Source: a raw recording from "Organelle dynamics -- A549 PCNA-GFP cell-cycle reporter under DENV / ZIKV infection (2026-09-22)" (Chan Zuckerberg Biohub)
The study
Live A549 human lung adenocarcinoma cells, endogenously tagged with PCNA-GFP, were left uninfected or infected with Dengue or Zika virus at MOI 5 (70,000 cells seeded per well) and imaged in 3D on the mantis label-free and light-sheet microscope. The collection records organelle and cell-cycle dynamics under infection.

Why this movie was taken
It is one of 28 fields of the uninfected control well, C2, for comparison with the Dengue (C3) and Zika (C4) wells; it was not chosen for what it shows. Left panel: fluorescence, white = PCNA, a reporter of DNA replication foci in S phase. Right panel: label-free phase of the same field, one plane. 91 frames, 30 min apart, from 3 h to 48 h after the other wells were infected; 0.227 µm per pixel. The fluorescence is a projection that may not span the cells' whole depth, reduced in size, at fixed contrast with gamma 0.55; the brightest parts can saturate. Bleaching, drift and focus are not corrected. Fields of one well can overlap and are not independent replicates. Virtual-stain channels are not shown.

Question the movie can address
How do the PCNA signal, the cells and their coverage of the field behave over 45 h without infection?

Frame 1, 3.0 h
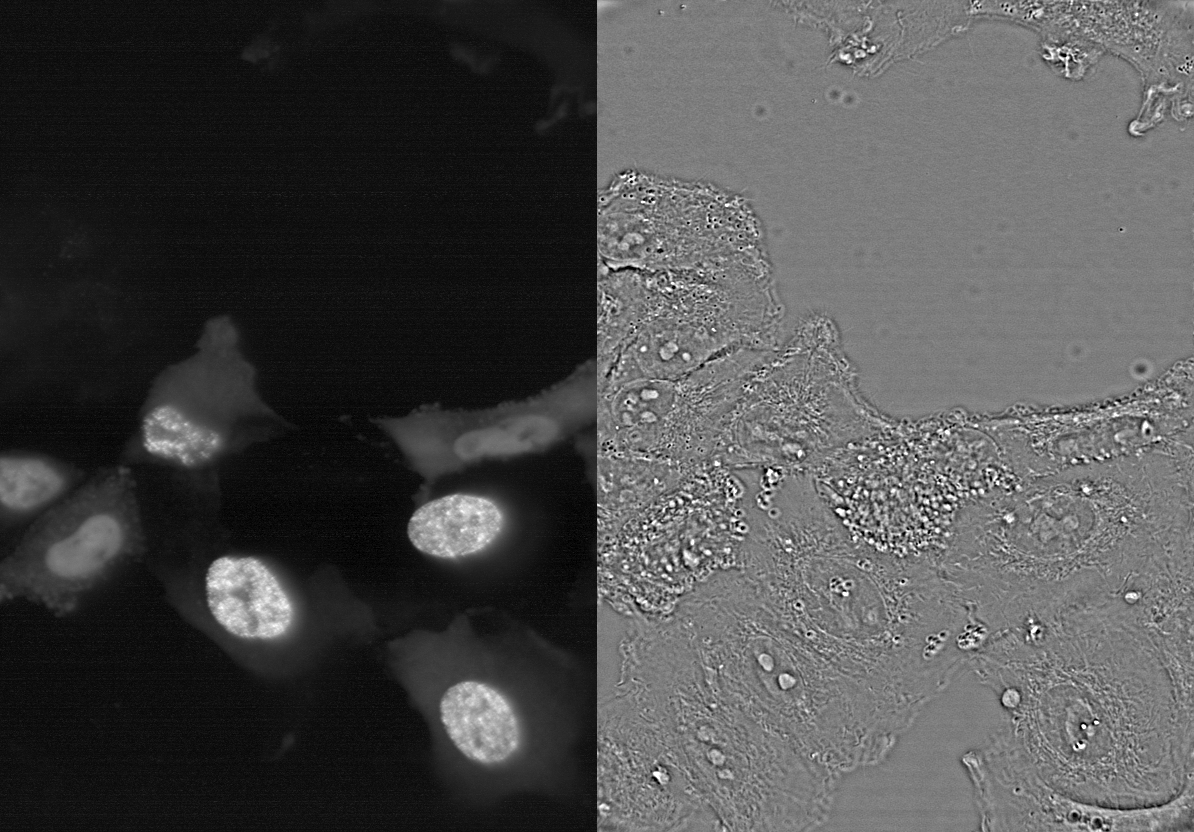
These A549 cells carry GFP on their own PCNA, the ring-shaped clamp that holds DNA polymerases on the template. From other work, PCNA is loaded at replication forks during S phase and clusters into foci, whose pattern shifts from many fine spots early to fewer, larger and brighter ones late; in G1 and G2 it is evenly spread in the nucleus [PMC5464964]. The uninfected well will show how cycling, migration and spreading run without virus.

The population is unsynchronised. Three oval nuclei hold dense, fine foci across the nucleoplasm, with darker gaps that partly match nucleoli in phase, so these cells are copying DNA, probably in early to mid S. A smaller, irregular nucleus near the free edge has patchy clusters around dark gaps, so it is replicating too, though one frame does not place it within S. The elongated cell along that edge, a granular cell to the left and a nucleus at the field's left margin have weaker, smooth nuclear PCNA, consistent with G1 or G2. Several neighbours with clear nucleoli show almost no PCNA; they may be untagged, low expressers or quiescent.

The cells form a flat, incomplete sheet bordering a large bare area, about a third of the field with a smaller gap below. Two cells are packed with refractile granules, possibly lipid droplets or lamellar bodies, which A549 cells can make.

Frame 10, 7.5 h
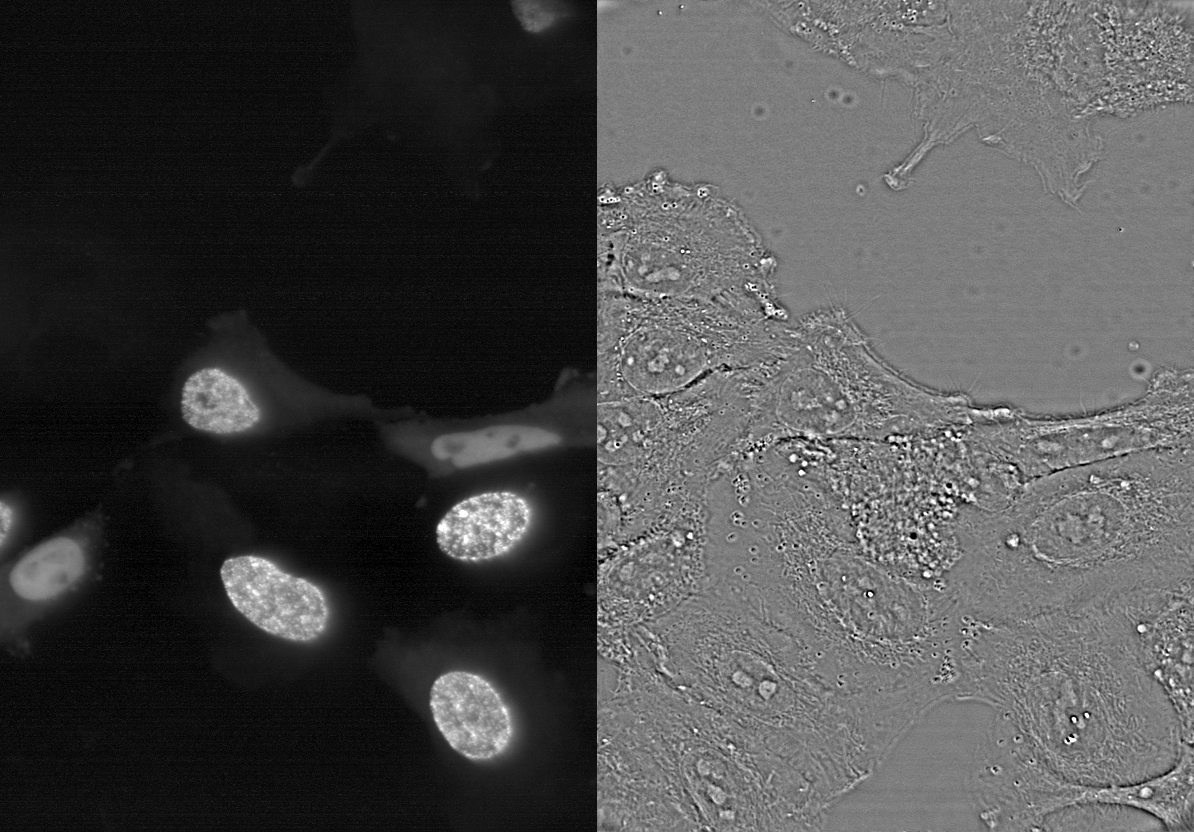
DNA replication advances through S phase without any labelled cell dividing in view. The oval nucleus below the elongated edge cell moves from dense, fine PCNA foci to discrete, brighter spots, many along its rim, by 7.0-7.5 h. This fits forks leaving early-replicating euchromatin for peripheral heterochromatin in mid S. Its neighbour near the lower gap shows only a few brighter foci, so it probably lags.

One cell starts copying its DNA here. The nucleus at the left margin, smooth at 3.0 h, fills with foci by 3.5 h, the fastest sign of clamps loading at newly fired origins; the granular cell beside it stays smooth. The irregular edge nucleus exchanges its patchy clusters for finer, more even foci as it enlarges and rounds, so it is probably in early S. The central nucleus likewise fills its dark gaps and lengthens. The elongated edge cell stays smooth, so it has neither entered nor left S.

The edge cell stretches toward that cell until the two appear to touch, while its cytoplasmic signal dims, perhaps through thinning, nuclear import or bleaching. Across the bare area, the opposite cells push out thin lamellae, leaving narrow, pointed extensions by 7.5 h.

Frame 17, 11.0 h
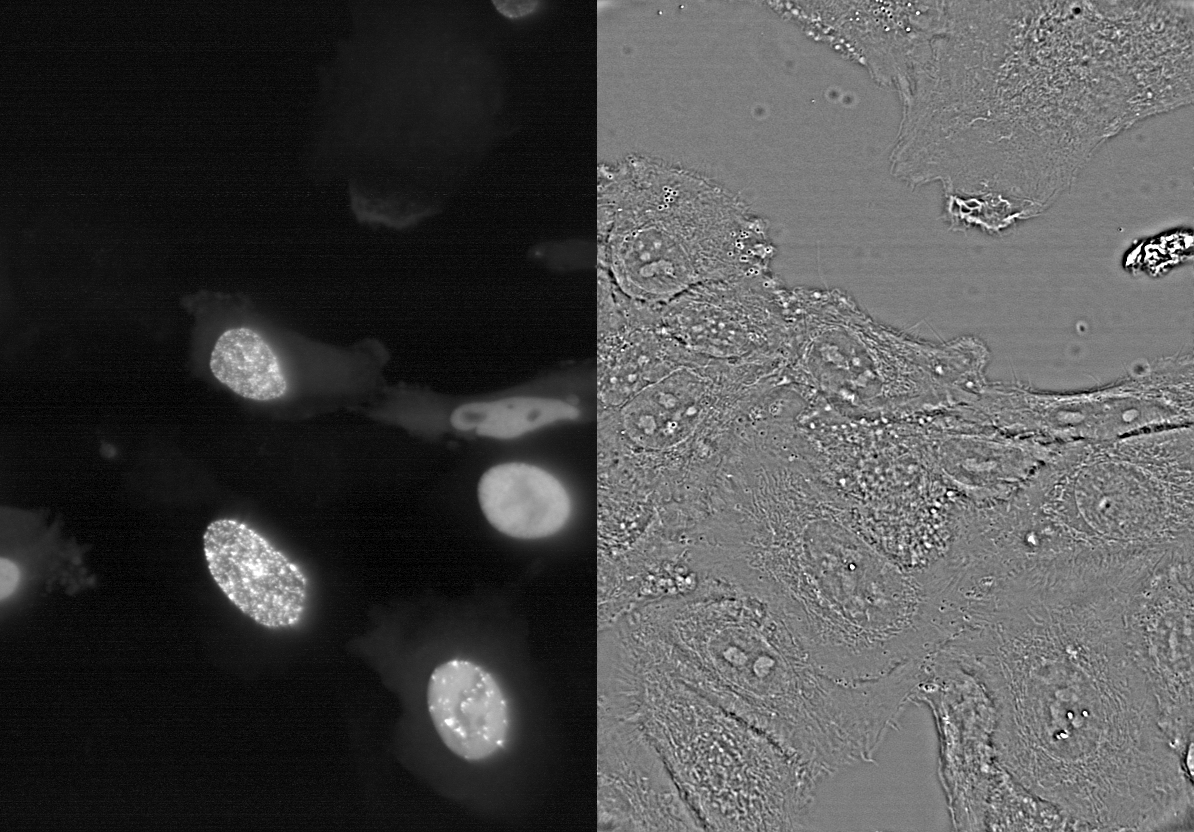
The first S phase finishes in this interval. In the nucleus below the elongated cell, PCNA foci merge into fewer, very bright clusters by 9.0 h, then give way to a smooth, bright nuclear pool by 9.5-10.0 h. This fits the last heterochromatin being copied and clamps coming off as forks terminate, so the cell has probably entered G2. The lagging neighbour repeats the sequence, coarsening at 10.0-10.5 h and keeping only scattered foci over a rising diffuse pool at 11.0 h. The central nucleus now shows discrete rim foci, suggesting mid S, while the edge nucleus stays finely speckled.

Beside the probable G2 nucleus, the elongated cell's dimmer nucleus and visible cytoplasmic PCNA make G1 likelier for it, though expression may differ.

Across the bare area, the narrow extensions give way to a broad lamella with a folded, ruffling tip. At the lower gap, an unlabelled cell retracts to a thin strand at 8.0 h and two abutting bodies stand there by 8.5 h. Both bleb from 9.0 h, and one then the other flattens by 11.0 h. Blebbing followed by spreading makes division likelier than death, although two overlapping cells remain possible.

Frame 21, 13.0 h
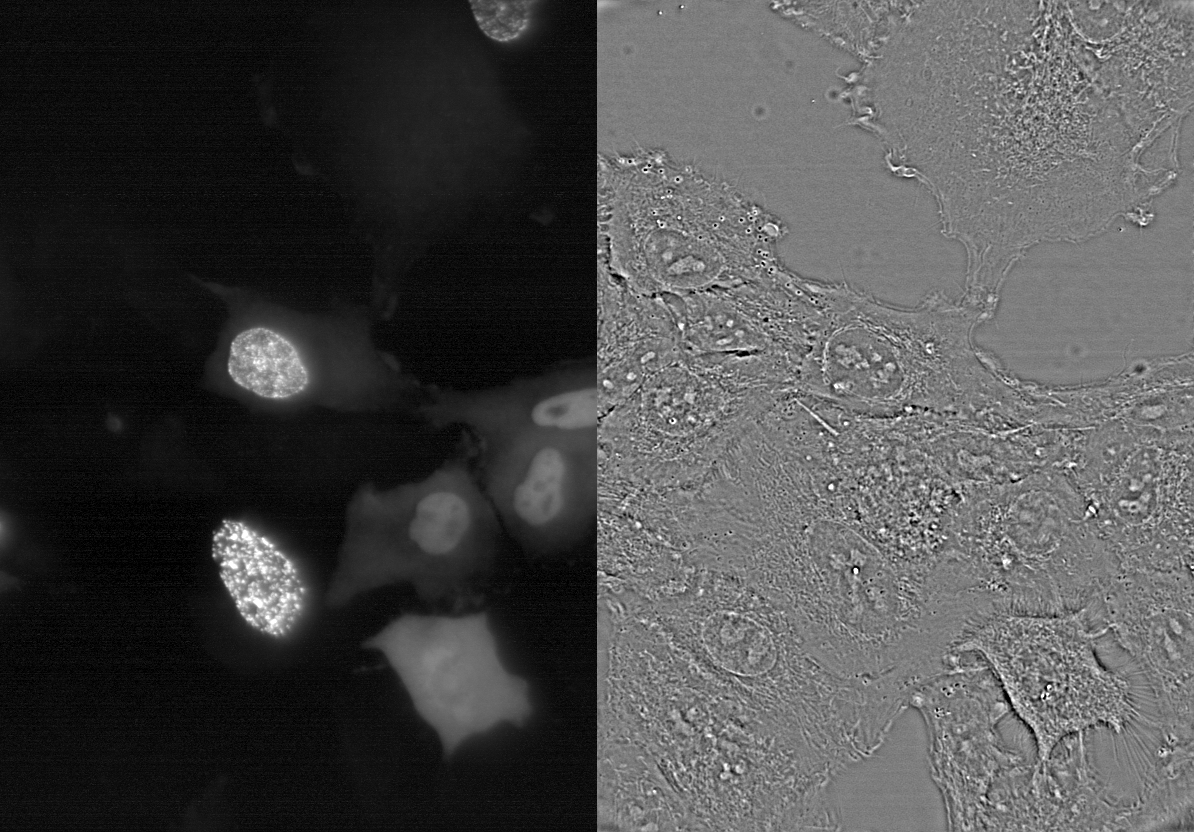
The probable G2 cell divides, confirming that its smooth PCNA pool followed S phase. By 11.5 h it has rounded and PCNA fills it evenly, as expected once the nuclear envelope opens; by 12.0 h two daughters lie side by side. PCNA concentrates in their nuclei again by 12.5 h, probably through import after the envelopes re-form. Their dim, smooth nuclei and visible cytoplasmic PCNA resemble the elongated cell, supporting G1 for it.

The lagging neighbour follows. Its last foci are gone by 11.5 h, leaving PCNA diffuse around dark nucleolar regions. By 13.0 h the cell has contracted onto retraction fibres and its nuclear boundary has blurred into evenly spread PCNA, so it is probably entering mitosis, about 1.5-2 h after replication ended. An unlabelled cell in the lower part of the sheet also divides: at 11.5 h it is pinched on retraction fibres with two separated chromosome bands in phase. Lack of PCNA signal therefore does not mean quiescence.

The central nucleus coarsens toward later S, while the edge nucleus gains a peripheral rim of PCNA. Across the bare area, the lamella advances, retracts, then reaches the edge cell by 13.0 h, bridging the gap.

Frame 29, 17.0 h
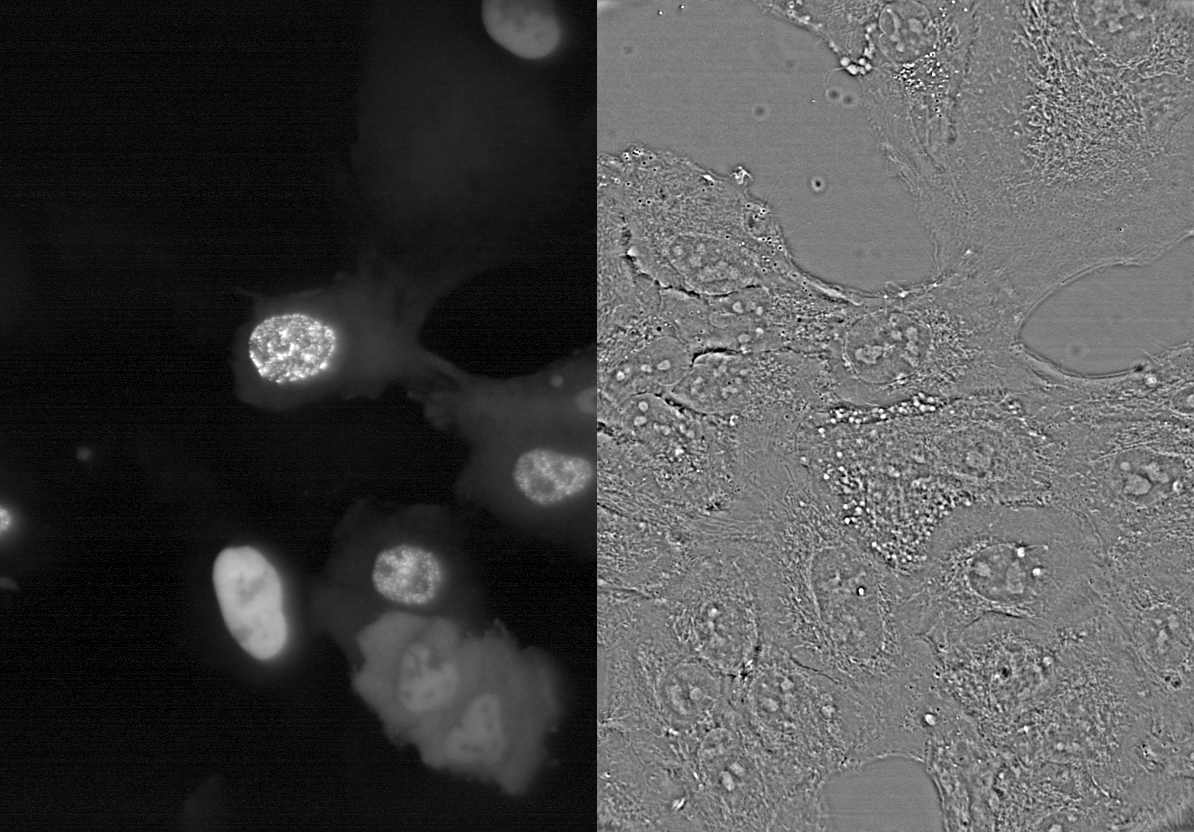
The two probable daughters of the earlier division re-enter the cycle. The left one gains fine PCNA foci by 16.0 h and the right one by 17.0 h, as expected when clamps load at early-firing origins. Birth near 12.0 h implies G1 of only about 4-5 h, and their near-synchrony fits sisters inheriting similar readiness to replicate.

The lagging cell completes mitosis, rounding by 13.5 h and becoming two cells by 14.0 h. PCNA then concentrates only modestly in their nuclei. The central nucleus loses its coarse foci, keeping a few spots at 14.5 h and becoming smooth by 15.5 h; the nucleus across the gap follows by 16.5 h. Both are probably in G2. The edge nucleus now forms coarser clusters, suggesting mid S.

Unlabelled cells keep dividing too. One on the left contracts at 13.5 h with condensed chromosomes visible in phase and is two bodies by 14.0 h; another lower down is pinched into two lobes at 14.5 h, and extra nuclei fill that spot afterwards. The bridging lamella widens into a broad contact, and the bare area shrinks to about 12% of the field.

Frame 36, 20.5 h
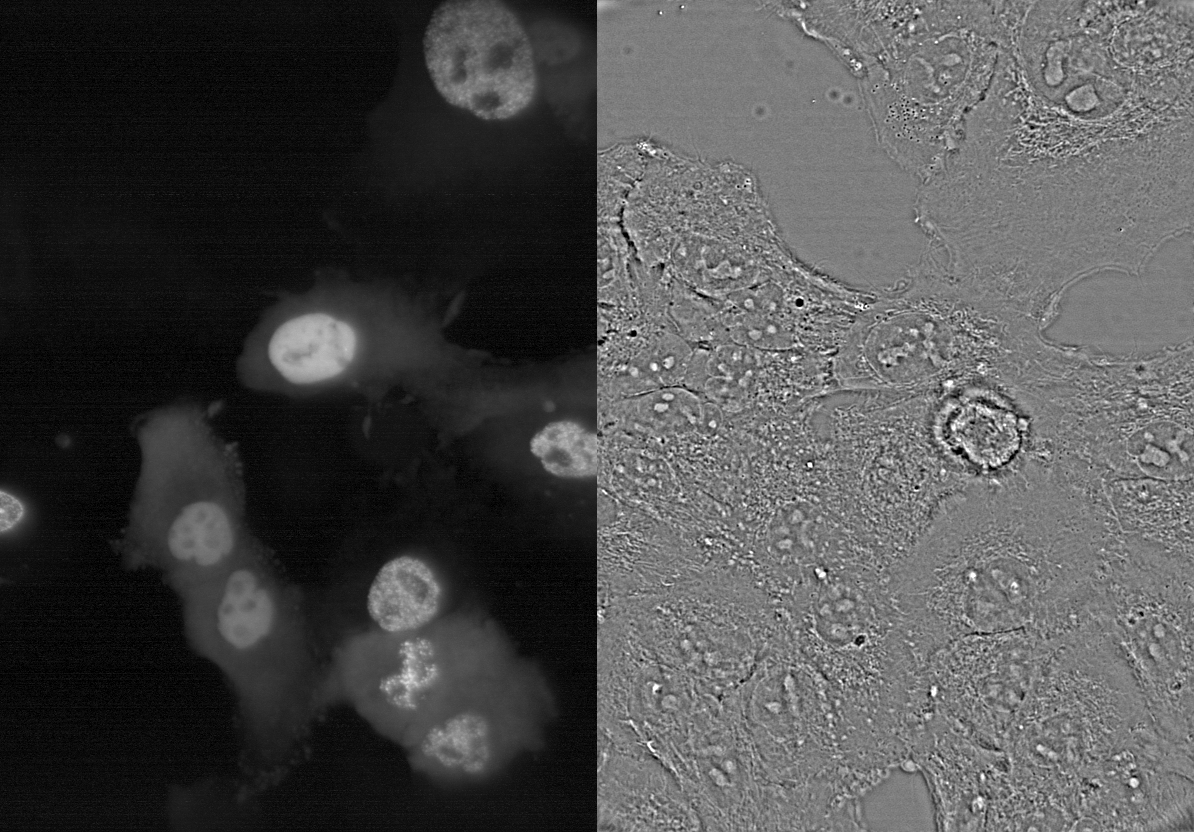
Two G2 cells divide, confirming both calls. In the central cell, PCNA spreads through the rounded body at 18.0 h, with a darker central band that is probably metaphase chromosomes excluding unbound PCNA. Two daughters are apart by 18.5 h and spread by 19.0 h, and PCNA re-accumulates gradually in their smooth nuclei, consistent with G1. Replication ended near 15.5 h, so G2 lasted roughly 2-2.5 h, close to the earlier cells. The cell across the gap, smooth since 16.5 h, rounds at the field's margin at 19.0 h as its PCNA dims and spreads; a small, faint nucleus lies there by 20.5 h, probably one of its daughters.

The edge nucleus finishes S phase: its coarse clusters shrink to a few bright spots at 19.0 h and a smooth pool by 19.5 h, so it is probably in G2. The lagging cell's daughters start replicating at 20.0 and 20.5 h, about 6-6.5 h after birth, again nearly together, even though one nucleus is lobed. The first pair remains in S.

A large, finely speckled nucleus enters from above, a different cell from the dividing one beside it. The unlabelled granular region reorganises, and a cell there rounds by 20.5 h, possibly for mitosis. The lower gap narrows.

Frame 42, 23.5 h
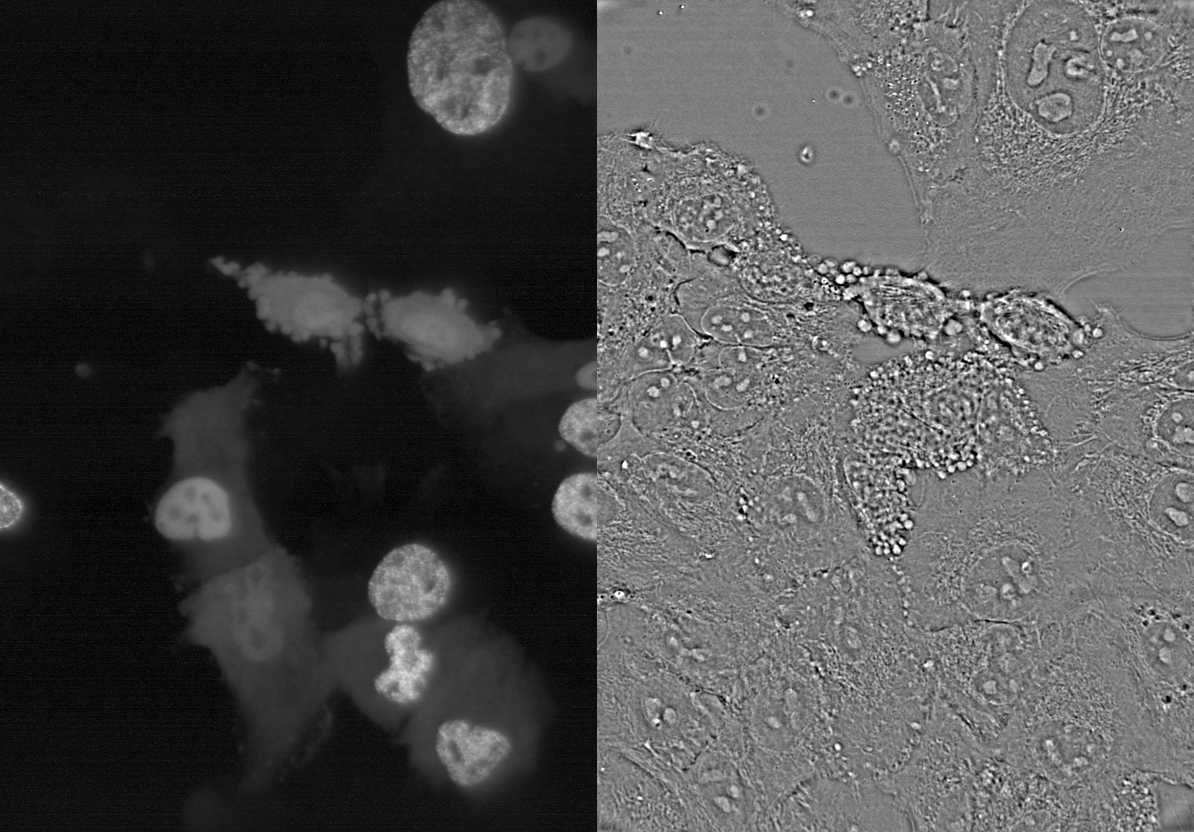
The edge cell divides, confirming its G2 call. Its nuclear PCNA stays bright and smooth through 22.0 h, then fills the whole cell at 22.5 h as it pulls in and leaves retraction fibres, so the envelope has probably opened. By 23.0 h a furrow separates two blebbing halves, and by 23.5 h the daughters spread with slight nuclear PCNA, which suggests import is resuming. G2 lasted roughly 2.5-3 h, a little longer than before.

The central cell's lower daughter behaves unexpectedly: between 22.5 and 23.0 h it loses most nuclear PCNA while its cytoplasm brightens, without rounding. At about 4 h old, mitosis is unlikely; interphase nuclear-envelope rupture is my best guess. Its sister keeps its smooth nucleus.

Three poorly labelled cells also divide. Two round in succession and become paired, blebbing bodies by 21.0 and 21.5 h. A third, on the free edge, retracts at 22.0 h and is round at 22.5 h with a metaphase plate visible in phase; by 23.0 h a cleft separates two blebbing daughters, which flatten back over the edge by 23.5 h. The lower replicating nuclei remain in S.

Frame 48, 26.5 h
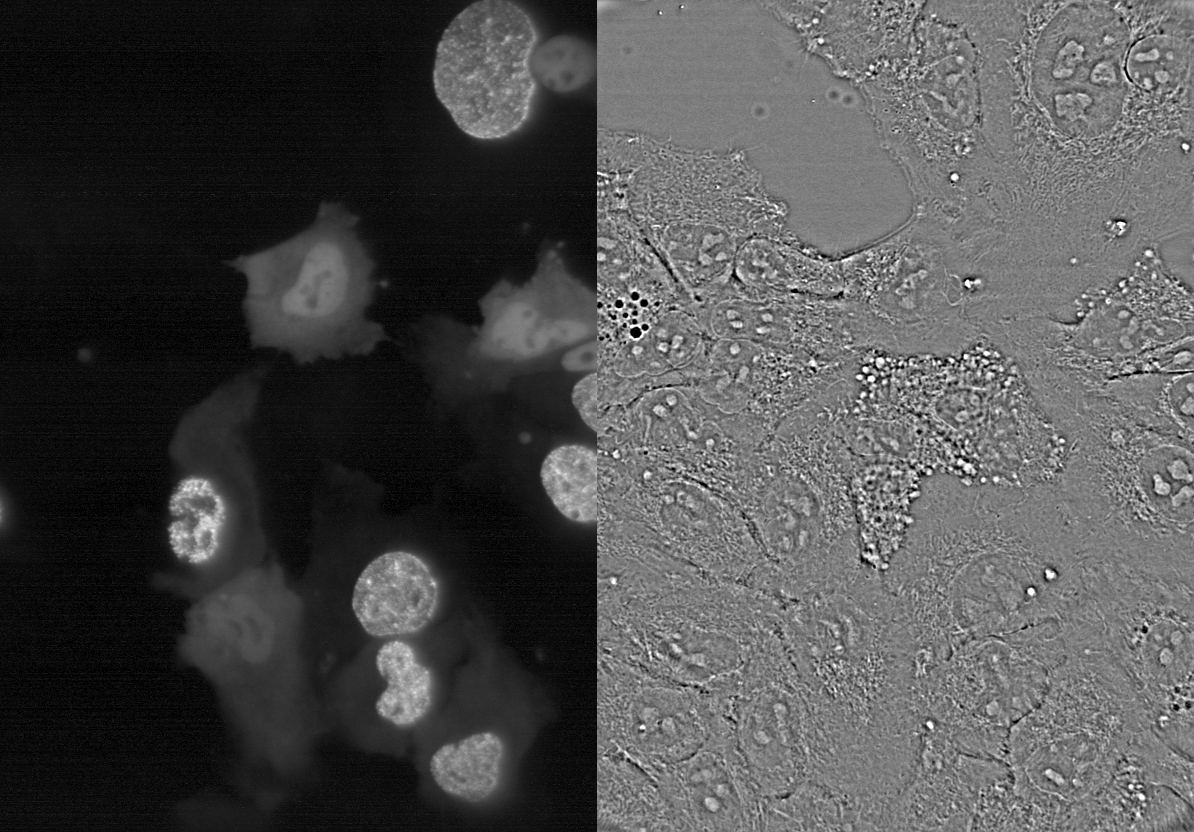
The central cell's upper daughter enters S phase abruptly: its nuclear PCNA is smooth at 24.5 h but gathered into bright foci around dark, probably nucleolar, gaps by 25.0 h. That gives a G1 of about 6.5 h, close to the lagging cell's daughters. Its lower sister does not follow. PCNA partly returns to that lobed nucleus by 24.5-25.0 h, then evens out with the cytoplasm again by 25.5-26.5 h, without rounding. This loss, recovery and second loss strengthens my guess of repeated envelope rupture and repair, though I cannot see the envelope. In other cells ruptures usually reseal within minutes [PMC10933478], so depletion lasting about an hour each time would need slow or failing repair; it may also be delaying replication.

The edge cell's daughters re-form import-competent nuclei, which regain smooth PCNA as they spread. A thin, straight strand, probably the midbody bridge, links them at 24.5-25.0 h and is gone by 25.5 h, suggesting abscission about 2-2.5 h after furrowing.

The lower nuclei stay in S, the roundest gaining rim foci that suggest mid S. Spreading cells narrow the bare area further.

